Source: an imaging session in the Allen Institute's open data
# The picture being flashed shifts the standing activity of inhibitory cells in mouse visual cortex

A mouse watches a familiar photograph flash on and off. One might expect the inhibitory neurons of its visual cortex to answer each flash and then return to a common resting level. In this animal the level between flashes depended on which photograph was being shown. Two pictures out of eight held most inhibitory cells high, even through the half-second blanks, and the shift in their calcium signal was more than twice the average response to a flash.

A small, mostly deeper group of cells, about 6% of the total, did the reverse. They answered flashes strongly, fell quiet on a plain screen, and sank when the majority surged. The two groups may inhibit each other, with the picture tipping the balance, or they may simply receive different excitatory input. The evidence comes from one session in one mouse.

## The circuit and the experiment

The upper layers of primary visual cortex contain several families of inhibitory interneuron. From other work, parvalbumin cells inhibit the bodies of excitatory neurons, and somatostatin (SST) cells inhibit their dendrites as well as many other interneurons. Cells that make vasoactive intestinal peptide (VIP) mainly inhibit SST cells. Layer 1, just under the surface, has interneurons of its own. VIP and SST cells have opposite tastes: weak contrast favours VIP cells, while strong contrast drives SST cells and suppresses many VIP cells (Millman et al., 2020, eLife).

In this adult female mouse, all inhibitory families were targeted with the calcium sensor jGCaMP8s. The recording followed 566 cell bodies in a column 400 µm wide, at eight depths from 24 to 292 µm, about 9.5 times a second. Cell types were not identified, so any family name attached to a group below is a guess. Activity is given in points, where one point is a 1% rise in fluorescence over the cell's baseline (ΔF/F).

The mouse saw five minutes of grey, an hour of the task, five more minutes of grey, and ten showings of a 30-second film. In the task, one of its eight training pictures flashed for a quarter of a second every three quarters of a second. Licking when the picture changed earned water. About 4% of flashes were left out.

In the first half hour the mouse reported 91 of 109 changes, and also licked at about one unchanged flash in ten. It then gave up, reporting 2 of 111 in the last twenty minutes. It kept running throughout, moving for 83% of the task and averaging 34 cm/s. These are therefore the interneurons of a very active animal, seen both working and no longer working.

## Two pictures hold most of the cells high

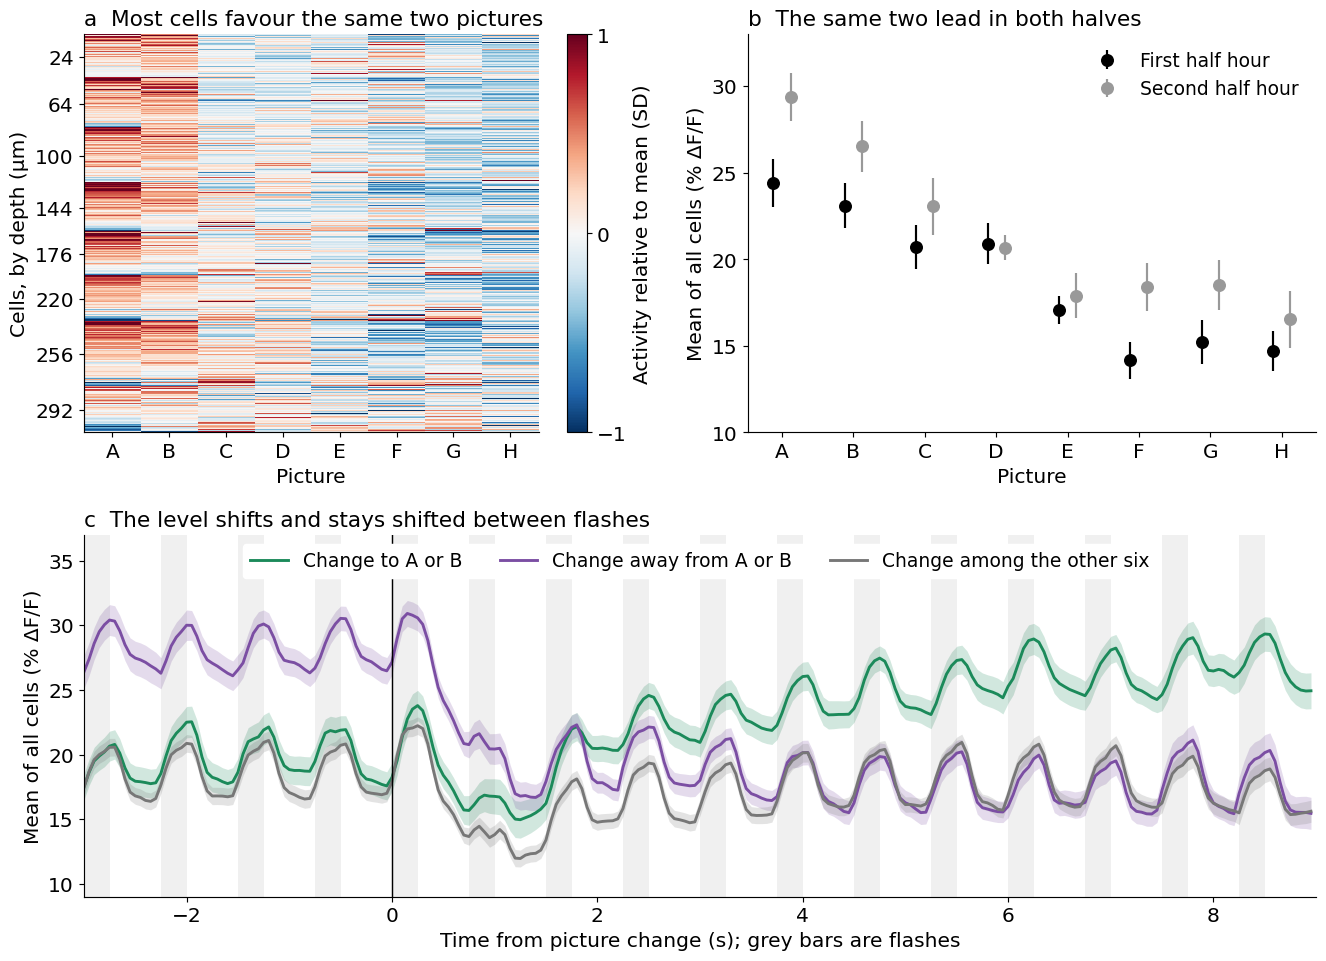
Call the pictures A to H, in order of the activity they produced (panels a and b). The ranking was graded, but A or B was the best picture for 69% of cells, where an even spread would give 25%. Once a picture had been repeating for three seconds or more, the population averaged 26.4 points under A and B and 18.8 under the other six. The same two led in each half of the hour. In all, the picture explained 18% of the flash-to-flash variance in the population's level.

The extra activity did not appear as a bigger step at each flash. A flash added 3.2 points under A and B and 3.4 under the others. The difference lay in the floor from which the flashes rose: just before a flash, with the screen grey, the cells stood at 24.6 against 17.2 points. The effect was 9.5 points in the top 100 µm and 4.9 at 220 µm and below.

Late in an omission, more than a second after anything had been shown, the pattern of fluorescence still identified the current picture in 98% of 164 held-out cases, against a chance rate of 12.5%. Much of this may be lingering calcium. Firing estimated from the calcium signal identified the picture less than half the time, and its excess under A and B, about 40% in ordinary blanks, shrank to about 5% during omissions.

Running does not explain the two levels. The mouse ran at 38.5 and 37.9 cm/s under the two sets of pictures, and the difference remained in its rare still moments and after it had stopped working. Cell bodies brightened nearly twice as much, in proportion, as the mesh of fibres around them. Any link to performance was loose. All 18 misses in the first half hour were changes to A, C or D, in the upper half of the ranking, yet the mouse caught all 15 changes to B.

After a change to A or B, fluorescence kept climbing, from 21.6 points at about two seconds to 26.6 at about seven (panel c). Under the other pictures it barely moved, from 17.3 to 17.9. VIP and parvalbumin cells are known to grow more responsive over seconds of sustained stimulation (Heintz et al., 2022, Nature Communications), and this may be the same process. However, estimated firing stepped up by the third flash and then stayed flat, about 36% above the other pictures. The raised level is well supported, but the slow climb may be calcium accumulating.

## Half the cells rise when pictures are absent

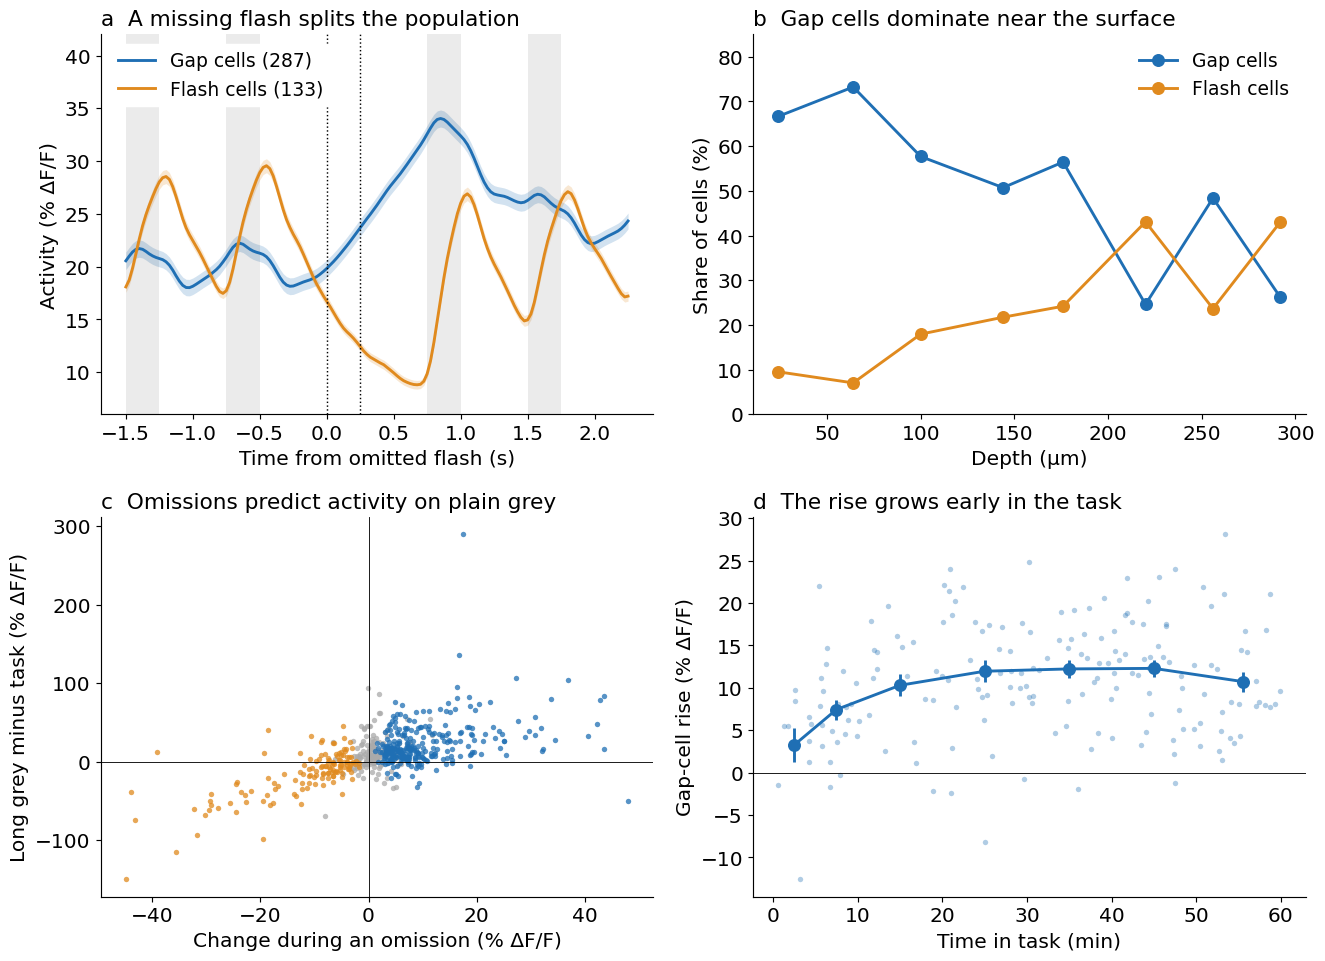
When a flash was left out, 287 cells (51%) rose, by 10.7 points on average, and 133 (23%) fell, by 11.6 (panel a). Call these gap cells and flash cells. They are two ends of a continuum, but each cell kept its place on it, with a correlation of 0.97 between alternate omissions. In the top 100 µm, gap cells outnumbered flash cells by 66% to 12%. At 220 µm and below, each made up 35% (panel b).

Ramping during omissions is a known property of VIP cells viewing familiar pictures (Garrett et al., 2020, eLife). Here it extended to two thirds of the cells in the shallowest plane, nominally in layer 1, which suggests that other families share it.

The ramp need not signal surprise. It began about 0.3 seconds before the flash was due, as it did in every ordinary interval, and simply carried on. When the task ended, gap cells went from 21 points to an average of 45 over the five minutes of grey, and were still at 42 in the last minute. Flash cells dropped from 23 to 7. A cell's response to one missing flash predicted its response to minutes of grey (rank correlation 0.58; panel c), even at similar running speeds. It did so equally for the grey before the task (0.59), although gap cells then averaged only 22 points, against 14 in the first five minutes of flashes.

Gap cells thus behave as if each flash pushes them down and an omission lets them recover for longer. Electrical recordings in the same task also found that visual cortical neurons ramp through omissions with no distinct response at the expected moment (Nitzan and Buzsáki, 2025, Science Advances). The high level under A and B, 29 points in gap cells against 18 under other pictures, may be a partial form of the same release.

## The rise in the gap doubles early in the task

Gap cells did not start the hour with their full response (panel d above). They rose 6.1 points during the 31 omissions of the first ten minutes and 11.6 during the remaining 154. In the first five minutes the rise was only 3.3. The growth appeared in 88% of gap cells and survived allowance for picture, licking and changes of speed. When the mouse gave up, the response stayed at full size, so it does not need an animal that is working for water.

Nitzan and Buzsáki also saw omission responses grow over a session. Here most of the growth was over within a quarter of an hour. The circuit might be learning the rhythm and its gaps. A plainer guess is that the first flashes after a long grey period suppress gap cells more deeply and for longer, and that this wears off. The first half minute of flashes did drive them from 27 points to about zero.

## Thirty-four cells move against the rest

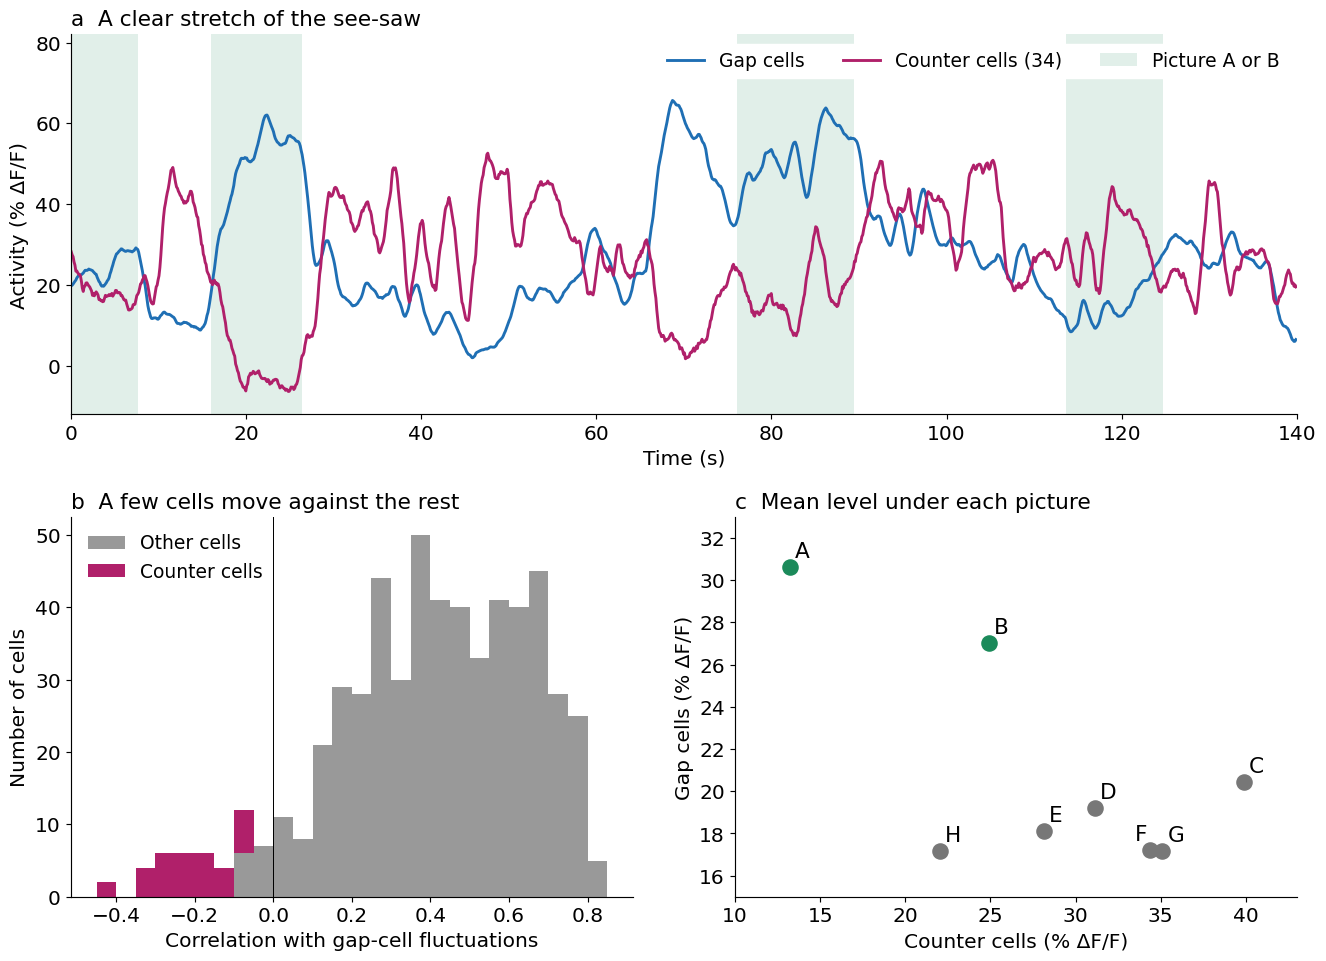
With picture, running, licking and slow drift accounted for, the interneurons still rose and fell together. One shared fluctuation carried 23% of the remaining variance, against 1% when cells were shifted in time relative to each other. Its swings lasted several seconds and covered the whole field. Cells in neighbouring planes correlated at 0.21 when less than 50 µm apart sideways, and still at 0.17 when more than 300 µm apart. Arousal is a natural candidate for its source, but no pupil record was available to test this.

Five hundred cells moved with the gap-cell average. Thirty-four moved reliably against it, where about six would be expected by chance (panels a and b). Call them counter cells. When such cells were picked from one half of the data, their average opposed the gap cells in the other half, with correlations of −0.32 and −0.51 for the two ways round.

Counter cells resembled each other in ways that played no part in picking them. Thirty-one were flash cells. Like other flash cells, they lay at a median depth of 220 µm, against 144 for gap cells. Each flash raised them by 12.6 points, twice as much as other flash cells and ten times as much as gap cells. They averaged 28 points during the task and about zero on grey. Being driven by flashes was not enough to make a cell an opponent, since the other flash cells moved with the gap cells (correlation 0.74).

Counter cells also reversed the picture effect, averaging 20 points under A and B and 32 under the rest. Over the repeats of A or B they declined from 26 to 20 points while the majority climbed. This profile would fit SST cells, which favour strong visual drive, mostly weaken during sustained stimulation, and inhibit other interneurons. A and B may simply offer little contrast to this patch of cortex, leaving SST cells weakly driven and their targets free. The pictures themselves were not available to check.

Two things limit this account. First, the see-saw does not hold for every picture (panel c). Picture H left both groups low, and the inverse relation across pictures (correlation −0.66, p = 0.07) rested on A, falling to −0.18 without it. Pictures probably also differ in the excitation they deliver to both groups. Second, the opposition appears only after the glow of surrounding fibres is subtracted; without that, the two groups correlate weakly and positively. Too much subtraction could create a false opposition. Against this, it survived a milder subtraction (−0.20, leaving about 20 counter cells) and was absent on grey (0.37 before the task, −0.05 after), where the same error should have produced it.

## The response to a change fades while the mouse still performs well

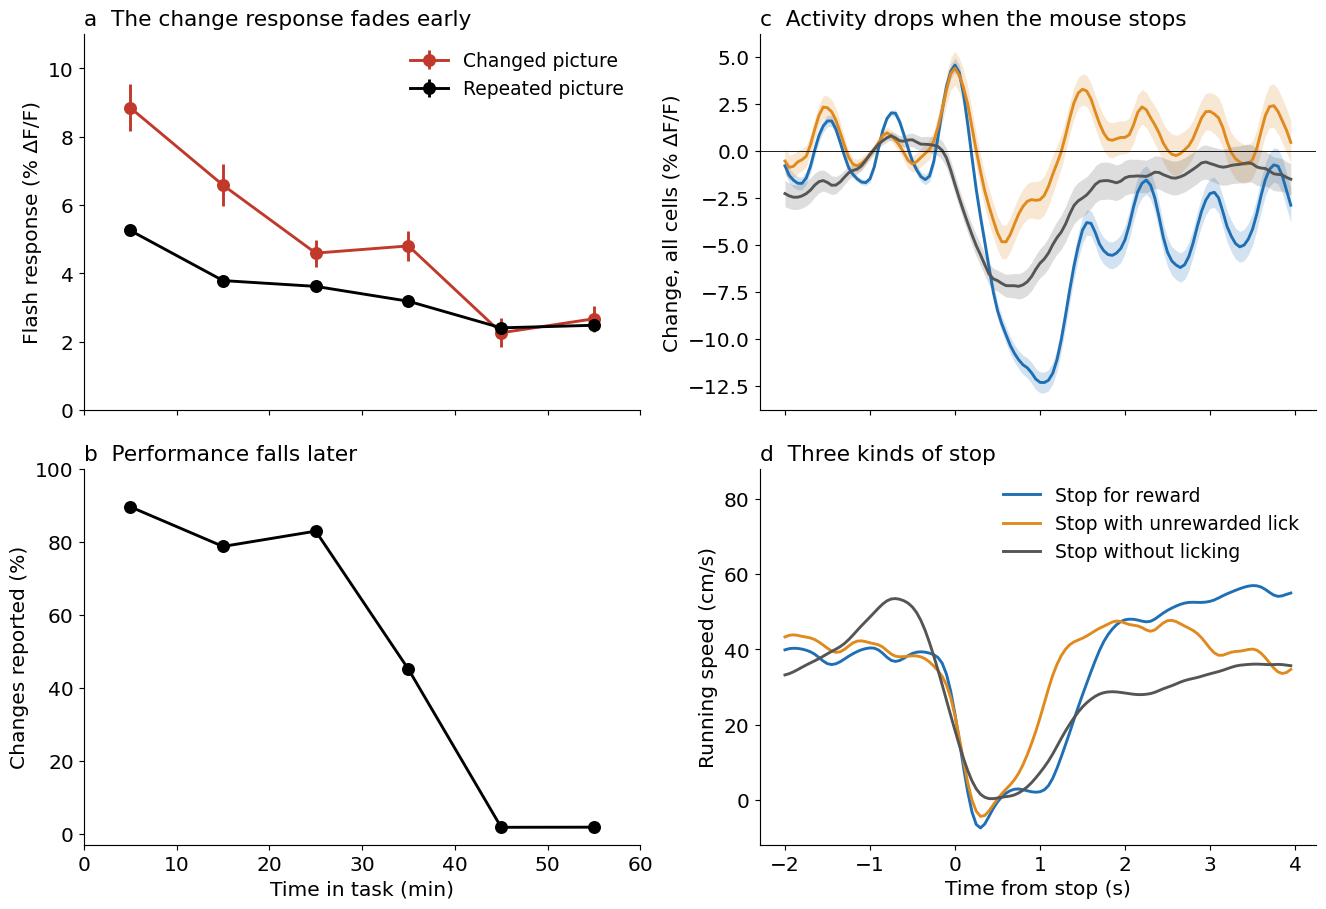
In the first ten minutes, a changed picture raised the population by 8.9 points within 0.3 seconds, before nearly all licks, while a repeated picture raised it by 5.3 (panel a). By the third ten minutes these responses were 4.6 and 3.6. The extra response to a change had shrunk by about 70%, yet the mouse still reported 83% of changes, compared with 90% at the start (panel b). In the last twenty minutes the population answered changes and repeats almost identically, at 2.5 and 2.4 points.

Some cells still told them apart. In the first half hour, 193 cells responded more to a change than to a repeat of the same picture, and 16 responded less. In the last twenty minutes the counts were 35 and 41, and their effects cancelled.

A comparison of only the working and idle periods would suggest that engagement switches the change response on. Yet most of the loss came before the mouse quit, and only the last third went as it gave up. Nor did the population's average response distinguish 114 hits from 46 misses in the first forty minutes (5.9 and 5.7 points).

The decline held after allowing for picture and running. It was not a general dimming of the sensor either. Counter cells kept their response to repeated flashes, 13.6 points early and 12.3 late, while that of all other cells fell from 4.7 to 1.8. Slow habituation of excitatory input could do this. So could a modulatory signal that wanes as thirst is satisfied, well before behaviour shows it. This session cannot separate the two.

## Most interneurons fall when the mouse stops

Because this mouse ran so much, the informative events were its stops (panels c and d above). Across 101 stops without licking, nearly all in the second half hour, 442 cells fell and only 9 rose, and the population lost 6.6 of its 23 points. Counter cells lost the most, 15.6 points against 4.8 for gap cells. Running therefore lifts both sides of the see-saw together.

For counter cells, running added 19 points during the late flashes but only 4 on grey, where the mouse stood still for just half a minute. In other work, SST cells rose with running during visual stimulation and hardly at all in darkness, but a grey screen served as well as a pattern (Pakan et al., 2016, eLife). On this evidence, counter cells match SST cells only in part.

Stops for reward brought a deeper fall, 10.5 points or half the standing level, with 490 cells down and 14 up. Here gap cells lost twice as much as counter cells. Stops with an unrewarded lick were briefer and cost 3.2 points. This does not establish a reward signal. Rewards always followed a picture change, and late changes that drew no lick were themselves followed by a 3.5-point dip. Also, the cells that dimmed most specifically during reward tended to be those whose brightness drifted down over the hour (correlation 0.57). Licking probably shifted the brain slightly out of focus, adding an artefact to a real loss of drive.

## A film briefly raises both sides

The start of the film broke the usual trade-off. During its first showing the population averaged 48 points, against 27 over the next nine, and 86% of cells were more active. Counter cells rose from about zero on the preceding grey to 38 points. Gap cells, already at 42, were not pushed down as they had been by the first flashes. They reached about 60 in the first ten seconds and averaged 50 over the showing. From the second showing on they had settled at 24, while counter cells held at 43. The contrast remained when only running periods were compared.

Gap cells can evidently be highly active under strong visual drive, so release from suppression is not their only mode. VIP cells are known to be driven by novel pictures and suppressed by familiar ones (Garrett et al., 2020), and an abrupt film after five blank minutes may recruit the same input, or simply arouse the animal. This happened only once, so it is the least certain observation here.

## What the session adds

In this mouse, the interneurons nearest the surface favoured an empty screen and two particular pictures. A small, deeper group followed the flashes faithfully for the whole hour and opposed the rest. Running raised both groups, and most of the population's extra response to a change wore away before performance did. A picture's influence spanned the half-second blank between flashes, but may last little longer. After a change, fluorescence bore the mark of the previous picture for about three seconds, while estimated firing showed no clear trace of it. Whether the counter cells are SST cells, and whether they cause the suppression, would take molecular identification and selective silencing to decide.

